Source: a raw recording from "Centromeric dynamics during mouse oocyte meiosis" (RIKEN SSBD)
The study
Confocal time-lapses of mouse oocytes in meiosis, dealing with SUMO, PIAS ligases, Sgo2 and PP2A at centromeres, and with centromeric cohesion.

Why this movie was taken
It is one of a set of raw recordings, four with a cleavable and four with a non-cleavable (nc) Rec8 fragment, apparently made to compare the two; this one was not picked for what it shows and may be uneventful. The oocyte expresses mNeonGreen-PIAS(dn)-Rec8f-CENP-C: dominant-negative PIAS tethered to kinetochores through what is, by its name, a cleavable Rec8 fragment. Left: fluorescence, maximum projection of 10 planes 2.6 µm apart; green, the fusion; magenta, H2B-mCherry (chromosomes). Right: transmitted light, middle plane only. Field 30 µm, 0.119 µm per pixel; 145 frames about 5.58 min apart, 0 to 803.1 min. The starting stage is not recorded and no treatment time is given. Jumps of the whole field are probably re-centring. Contrast is fixed per channel for this movie, so a weak channel can show mostly background; bleaching is uncorrected, images are smoothed, and one missing frame is black. The projection hides depth.
Question the movie was meant to answer (inferred): where is the tethered fusion over time, and how do the chromosomes behave in an oocyte carrying its cleavable form?

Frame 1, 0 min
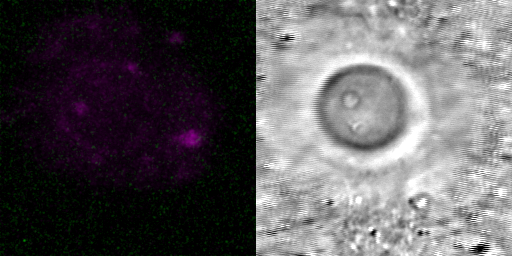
This is a fully grown mouse oocyte, still arrested in prophase of meiosis I. Its germinal vesicle is intact: a smooth nucleus roughly 22–25 µm across sits in granular cytoplasm and holds a single compact nucleolus about 10 µm wide, with small vacuoles inside.

When arrest ends, Cdk1 activation normally breaks down the germinal vesicle, and homologues condense as bivalents held together by Rec8 cohesin. At anaphase I, separase cleaves Rec8 on the arms, while Sgo2-PP2A keeps centromeric Rec8 dephosphorylated and resistant, so sister chromatids stay paired until meiosis II. The experiment places a dominant-negative SUMO ligase at kinetochores, presumably to block local SUMOylation. Judging by the fusion's name, cutting the Rec8 linker should free mNeonGreen-PIAS(dn) from the CENP-C anchor, so loss of kinetochore signal could report cleavage.

For now, H2B-mCherry is faint and spread through the nucleus, as expected of decondensed chromatin, with a few brighter patches that are probably heterochromatin clusters. A faint, thin ring of chromatin follows the nucleolar rim, which suggests the surrounded-nucleolus arrangement typical of oocytes competent to resume meiosis. The fusion shows no centromeric foci, only scattered noise inside and outside the nucleus; it is probably not yet expressed to a detectable level, although absence cannot be proved at this contrast.

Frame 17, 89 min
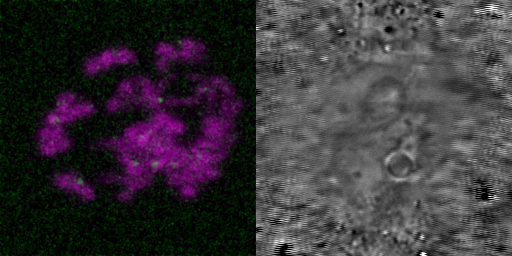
The oocyte has left prophase arrest: the germinal vesicle has broken down and the chromosomes have condensed. Chromatin changed first and gradually, with H2B-mCherry growing brighter from about 30–40 min and clumpier later, while the nucleolus stayed whole at 78 min. Within the next 6 min the nuclear boundary largely disappeared and the nucleolus collapsed from about 10 µm to a ring of roughly 5 µm, leaving one of about 3 µm at 89 min. So abrupt an end fits switch-like Cdk1 activation, which in other oocytes disassembles lamina and nucleolus together. The shrinking ring is probably the last of the nucleolus, though the small one has shifted and could be a vesicle.

H2B-mCherry now marks thick chromosome masses, some separate and others overlapping in projection, still spread over roughly the old nuclear volume. Condensation concentrates the histone, though continued H2B-mCherry synthesis may add brightness.

A few weak mNeonGreen foci lie on these masses by 89 min, at most 11 min after breakdown began; they are probably kinetochores carrying the CENP-C-anchored fusion. The diffuse mNeonGreen haze rose earlier, up to about 50 min, and then levelled off, suggesting a pool of fusion was already present before the nucleus opened. Anaphase is normally hours away, so these weak foci are an early baseline for any later loss.

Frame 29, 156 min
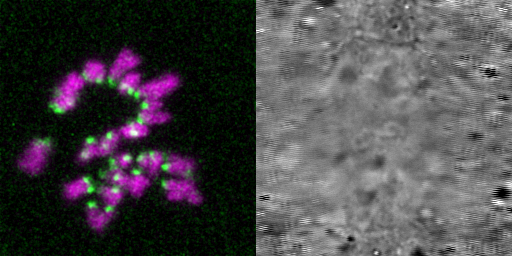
The oocyte has entered prometaphase I: its condensed chromatin has resolved into separate, compact bivalents, and their kinetochores have loaded the fusion. Loading was fast. The mNeonGreen foci went from barely visible to bright between 89 and 100 min, then sharpened from patches into discrete dots, many in pairs. The diffuse haze did not rise in step, so kinetochores probably captured an existing pool once the envelope opened, perhaps helped by Cdk1 activity, rather than waiting on new synthesis.

From about 134 min the bivalents rearrange into curved rows around a chromatin-free space, many with kinetochores facing inward and arms outward. In other mouse oocytes, early spindle microtubules push arms outward into such a belt. That probably applies here, though tubulin is unlabelled; one bivalent lies apart. Around them a granule-poor zone, sharply bordered at 123–145 min, suggests organelles excluded from the spindle region.

The foci persist, so nothing indicates linker cleavage yet.

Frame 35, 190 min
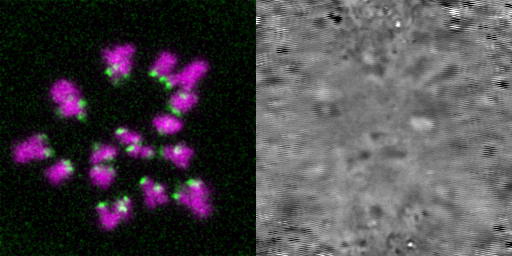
The bivalents are still in prometaphase I and are spreading apart, with no metaphase plate forming yet. The lower cluster loosens and the curved rows break into well-spaced bivalents, while the whole group widens only from about 22 to 24 µm. They are therefore mostly being redistributed around the central space. A growing ball of microtubules, unlabelled here, probably pushes arms outward while kinetochores make early, mostly lateral contacts; most fusion foci still face inward.

In transmitted light, a bright oval tracks one bivalent from 162 min, placing it in the middle plane, while several others coincide with dark smudges, suggesting they lie above or below. The bivalents may therefore still coat a shell more than form the flat belt I suggested earlier.

A central bivalent looked stretched at 184 min, with foci at both ends. This may be a transient opposing pull, though overlap could mimic it. The foci generally persist, so there is still no sign of linker cleavage.

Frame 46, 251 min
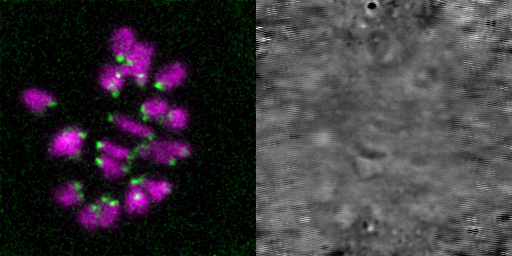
The oocyte is still in prometaphase I, but its central bivalents are now coming under tension. From about 223 min several lie as roughly parallel rods with fusion foci at opposite ends, and one lengthens from about 4 to 5 µm by 251 min. This suggests homologous kinetochores being pulled toward opposite poles, with the unlabelled spindle axis probably along the rods. The persistence strengthens the opposing-pull reading I offered for 184 min.

One bivalent seemed to part in its middle at 223–229 min, but its chromatin was continuous again at 240 min, so this was probably stretch or projection rather than segregation.

Peripheral bivalents mostly still turn their kinetochores inward, suggesting that stable biorientation is not general. The group narrows modestly along the presumed axis, yet no plate has formed and one bivalent remains outlying.

At 251 min a string of faint foci spans neighbouring central bivalents; these may be overlapping or stretched kinetochores. Bright foci elsewhere argue against general linker cleavage.

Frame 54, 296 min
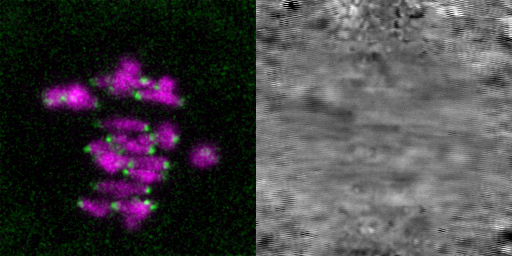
The oocyte is converting its bivalents from scattered prometaphase positions into a bioriented column, the beginnings of a metaphase I plate. Rods spread from the central group at 251 min to most of the column by 296 min. Many carry fusion foci at both ends and lie parallel, some nearly 6 µm long. Homologous kinetochores are probably replacing lateral contacts with end-on attachments to opposite poles, whose balanced pull centres each bivalent. The central part of the group narrows along this axis from about 17 to 11 µm; fine parallel streaks in transmitted light may be spindle fibres.

Congression is incomplete. The long-isolated bivalent reaches the upper group by 290 min, but at 296 min a pair of bodies, probably including it, stands away from the column on the same side, centred 7–8 µm out, so contact with neighbours has not yet brought stable alignment. Another body lies alone on the opposite side, about 8 µm out. Its origin is unclear; it may have moved towards a pole or come into view as the spindle turned.

The faint string of foci had resolved into discrete dots by 257 min, favouring transient overlap or stretch. Foci persist, giving no sign of general linker cleavage.

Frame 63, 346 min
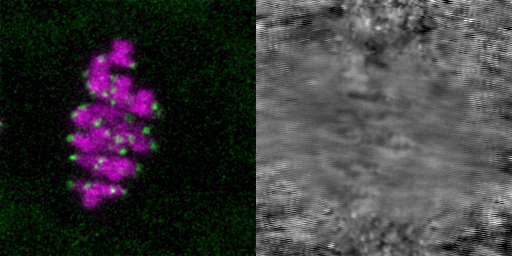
The oocyte is consolidating its metaphase I plate by returning most outlying bivalents, though at least one chromosome body remains misaligned. The lone body opposite the long-standing gap moves inward by 301 min and is no longer separate at 312 min. On the other side, three rounded bodies lie off the column at 312 min; two rejoin its upper part by 335 min. The third sits about 13–14 µm from the column centre from 323 min, probably near a spindle pole, and is leaving the field rather than disappearing.

Their rounded shape suggests low tension, consistent with incorrect attachments being released and remade, but univalents cannot be excluded. Another body extends outward at 335 min and is back by 346 min, so alignment remains dynamic.

The column closes its gaps and narrows from about 12 to 11 µm, with many fusion foci along its two pole-facing edges. Their persistence gives no sign of linker cleavage. The polar chromosome could sustain checkpoint signalling, although mouse oocytes often tolerate a few misaligned bivalents.

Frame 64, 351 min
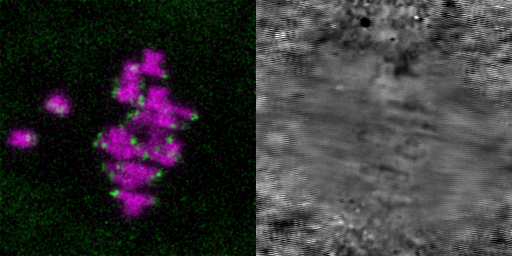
The oocyte's metaphase I alignment remains unstable: two chromosome bodies now lie on the same side of the plate, about 11 and 14 µm from its centre. The farther one matches the polar chromosome at the field edge at 346 min, brought back by re-centring, which supports the view that it had not disappeared. The nearer one is new in view. It may have left the column's near edge, where a gap has opened; that would need roughly 7 µm of movement in under 6 min, plausible for a kinetochore that loses one attachment and is pulled towards one pole. It could also have come into the imaged depth as the field shifted.

The farther body's fusion signal lies on its plate-facing side, so it may sit near or beyond the pole with its kinetochores turned inward. Whether either is a bivalent or a univalent is unresolved.

The remaining column is looser but still joined, with no separating halves, so this is not anaphase. Fusion foci persist, giving no sign of general linker cleavage.

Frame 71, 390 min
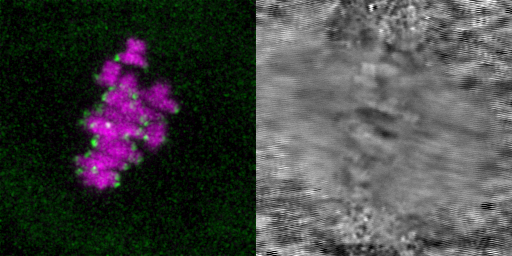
The oocyte recovers both polar chromosome bodies and, for the first time since the column formed, has no clearly isolated chromosome in view. Assuming they keep their order, the upper body first drifts out to about 13 µm from the column centre at 357 min, then moves in by about 6 µm in one interval, roughly 1 µm/min, and merges by 368 min. The lower one returns more slowly, reaching the column's edge at 379 min and joining it by 385 min.

Fusion foci lie mainly on their plate-facing sides during the return, so kinetochores probably lead. Pulling on microtubules from the opposite pole, or motor-driven transport along spindle fibres, would fit.

Biorientation still fluctuates: another body slips about 5 µm toward the opposite pole at 385 min and is touching the column again at 390 min. The column shortens from about 20 to 18 µm and tilts, perhaps as the spindle turns. Fusion foci persist and no halves separate, so there is still no sign of anaphase or general linker cleavage.

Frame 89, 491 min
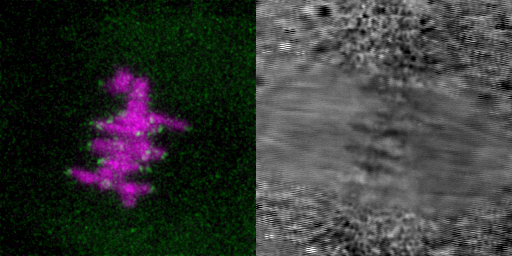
The oocyte remains in metaphase I, its bivalents pulled into a tighter but uneven plate. The column straightens, shortening from about 18 to 16 µm, and its bivalents become slender parallel rods along streaks that are probably spindle fibres. Bipolar pull has probably increased as attachments mature.

At the top of the plate, two compact bodies persist until 457 min; at 407–424 min at least one has foci at both spindle-facing corners. That fits a bioriented bivalent with arms thrown outward, so roundness alone is weaker evidence of low tension than I suggested earlier.

From about 435 min, rods project toward opposite poles, reaching 3–5 µm beyond the core at 491 min, some with foci at their tips. They come and go between frames and may be stretched or off-centre bivalents, univalents, or an early loss of arm cohesion; no halves separate.

The foci have dimmed progressively, to about half their prometaphase brightness by 491 min, while diffuse fusion in the surrounding cytoplasm has more than doubled. Supply is therefore not falling overall. Bleaching, slow loss from kinetochores or partial linker cleavage could each contribute, but kinetochores carrying the non-cleavable fusion in sibling oocytes fade similarly before anaphase, so cleavage is not needed to explain it.

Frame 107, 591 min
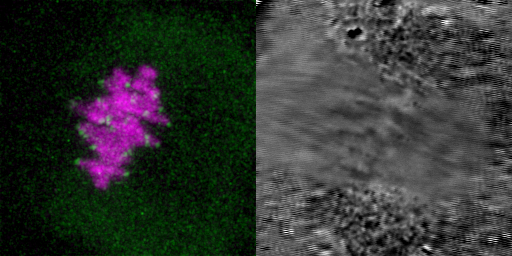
The oocyte is still in metaphase I more than eight hours after germinal vesicle breakdown, with bivalents moving about the plate rather than segregating. Both rods that projected poleward at 491 min are no longer prominent by 508 min; one draws back into a rounded body at the plate's edge, which remains distinct until about 530 min. Another rod extends about 3–4 µm beyond the core at 558 min, usually with a focus at its tip, and stays out until 586 min before shortening by 591 min. Such reversals fit bivalents that oscillate or stretch under opposing pull, and make the lasting loss of arm cohesion I raised earlier less likely, though univalents remain possible.

The plate shortens only slightly, from about 16 to 15 µm, and tilts together with the spindle-like streaks by 591 min, so the whole spindle is probably turning.

Fusion foci remain distinct, many at pole-facing edges. Their earlier fading has stopped at about half the prometaphase brightness, even as cytoplasmic fusion keeps rising, so nothing indicates general linker cleavage. Separase is presumably still restrained; a checkpoint fed by unstable attachments could explain that. Five other oocytes of this set all entered anaphase within about 8 h of breakdown, so this one is already late by comparison, though timing varies between oocytes.

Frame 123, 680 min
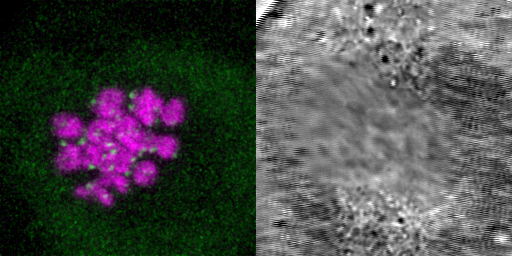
The oocyte is still in metaphase I. Its spindle has probably tipped toward the viewing axis, showing the plate closer to face-on. From 619 min the chromosome group widens from about 11 µm to 16 µm at 647 min and then stays near 14–16 µm, while its length stays near 14–15 µm, as a disc seen first on edge and then obliquely would do. The granule-poor spindle zone shortens and rounds over the same period, and its long parallel streaks largely give way to shorter mottling, which supports a turn of the whole spindle.

This view reveals a rosette by 664–680 min. Rounded bodies, probably bivalent arms, surround a crowded centre, and many fusion foci lie centrally or on their inward sides. Microtubule forces on arms probably help keep them outside the spindle core. A loosening plate could look similar, so some misalignment or univalents remain possible.

Chromatin has not split into two separating sets, and fusion foci persist. Anaphase and general linker cleavage therefore remain unsupported about ten hours after germinal vesicle breakdown.

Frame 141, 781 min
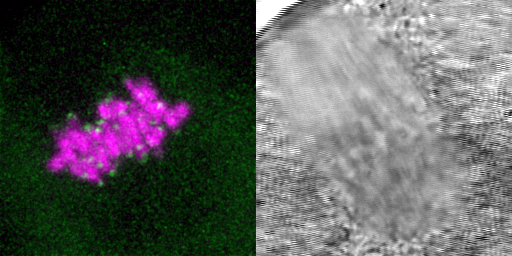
The oocyte is still in metaphase I, and its spindle has swung back to a side view, so the bivalents again form a plate seen on edge. The rosette persists until about 731 min. By 781 min the group has narrowed from about 13 to 9 µm while staying 17–18 µm long, and the granule-poor zone has lengthened, with parallel streaks crossing the plate. This supports tipping over the loosening plate I considered at 680 min. At 697–714 min, some rim bodies look like rings, a few with a central fusion focus, so they are probably whole bivalents seen end-on more than arms alone.

Fusion foci again line both pole-facing edges, as expected of bioriented homologues. At one end, a rod with foci at both tips stands apart at 747–764 min, then lies against the plate.

One end of the spindle zone now points toward the nearby oocyte surface, perhaps a step toward cortical positioning. More than 11.5 hours after germinal vesicle breakdown, chromosome sets have not separated and foci persist, so separase activation remains unsupported.

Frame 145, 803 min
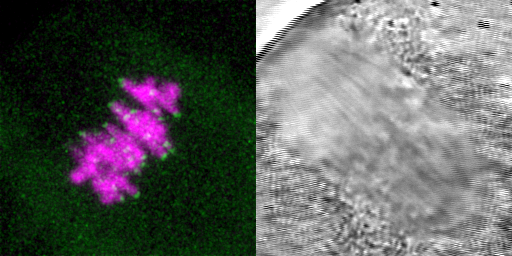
The oocyte ends the recording still in metaphase I, with its bivalents pulled into clearer poleward-oriented groups and no anaphase. From 792 min, chromatin-poor gaps open between neighbouring bivalents, leaving three groups by 803 min. The gaps run parallel to the spindle-like streaks, so these are neighbours spreading sideways, not homologues separating toward the poles. The two slimmer groups span about 8–9 µm along the axis with fusion foci at their opposite tips, as expected of homologous kinetochores under opposing pull; each may hold more than one bivalent.

The plate and streaks turn together by roughly 20–25°, so the whole spindle is probably still rotating beneath the surface.

Fusion foci remain distinct about 12 hours after germinal vesicle breakdown, at a little over half their prometaphase brightness and steady for hours. The kinetochore tether is therefore retained rather than fully stable, and the movie never tests the linker at anaphase. Five other oocytes of this set, with either linker, entered anaphase within about 8 h of breakdown, so this one is unusually late for the set. Prolonged checkpoint activity, imaging stress or individual variation could each explain that; because siblings with the same fusion divided, the dominant-negative PIAS alone is not a sufficient explanation.

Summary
Meiosis I depends on Rec8 cohesin holding homologues together as bivalents, so spindle pull creates tension until separase cuts the arms. The oocyte starts in prophase arrest with an intact germinal vesicle. Chromatin brightens from about 30–40 min; the nuclear boundary largely disappears and the nucleolus collapses between 78 and 84 min. Fusion foci brighten sharply by 100 min.

Bivalents arrange around a chromatin-free space from 134 min, many with kinetochores inward, then stretch between opposed kinetochores from 223 min. By 296 min they form a rough plate, as expected when opposite poles capture homologous kinetochores. Alignment stays unstable: bodies leave the plate and return between about 296 and 390 min, and rods project poleward and retract later. Meanwhile foci fade to about half their peak by 491 min, then hold steady, while cytoplasmic fusion keeps accumulating. The plate appears closer to face-on at 619–731 min and edge-on again by 781 min, probably because the whole spindle turns. At 803 min the oocyte is still in metaphase I, about 12 hours after germinal vesicle breakdown.

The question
The movie answers this partly. No centromeric fusion is detectable at 0 min; weak foci appear by 89 min and are bright by 100 min. At 190 min they mark kinetochores, often facing inward; at 351 and 591 min many line the plate's pole-facing edges, and at 803 min foci remain, some at opposite tips of stretched groups. Bivalents condense, congress and come under apparent tension, but never segregate, so the linker is not tested at anaphase here.

Other recordings of the set help. Three oocytes with the cleavable and two with the non-cleavable fusion all entered anaphase within about 8 h of breakdown. Foci faded beforehand with either linker, so the fading here need not mean cleavage. Afterwards, cleavable foci fell close to background while non-cleavable foci stayed visible, as expected if separase cuts the linker. Persistent foci here therefore fit separase that is not yet active. Because siblings with the same fusion divided, the fusion alone does not account for this oocyte's failure to divide, whose cause is unresolved.

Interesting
1. Fusion foci brighten within about 20 min of nuclear breakdown without a matching rise in haze. Kinetochores may capture a ready pool once the envelope opens; foci also appear soon after breakdown in sibling oocytes. Confidence in the timing is high, in the mechanism low. Faster imaging, with translation or Cdk1 blocked after breakdown, would help separate supply from regulated binding.

2. Chromosome bodies move 11–14 µm from the plate centre and return by 390 min, with foci mainly plate-facing. Incorrect attachments may be released and remade, with kinetochores leading the return. Confidence in the excursions is good; bivalent or univalent identity is unresolved. Full z-stacks with tubulin and Mad2 reporters, in oocytes with and without the fusion, would test this and whether a checkpoint holds this oocyte in metaphase.

3. The plate's face-on and edge-on views alternate with changes in spindle-zone shape, ending with one end toward the surface. The spindle may turn before anchoring at the cortex. Confidence is moderate; 3D tubulin imaging with actin inhibition would test the turn and its dependence on actin.

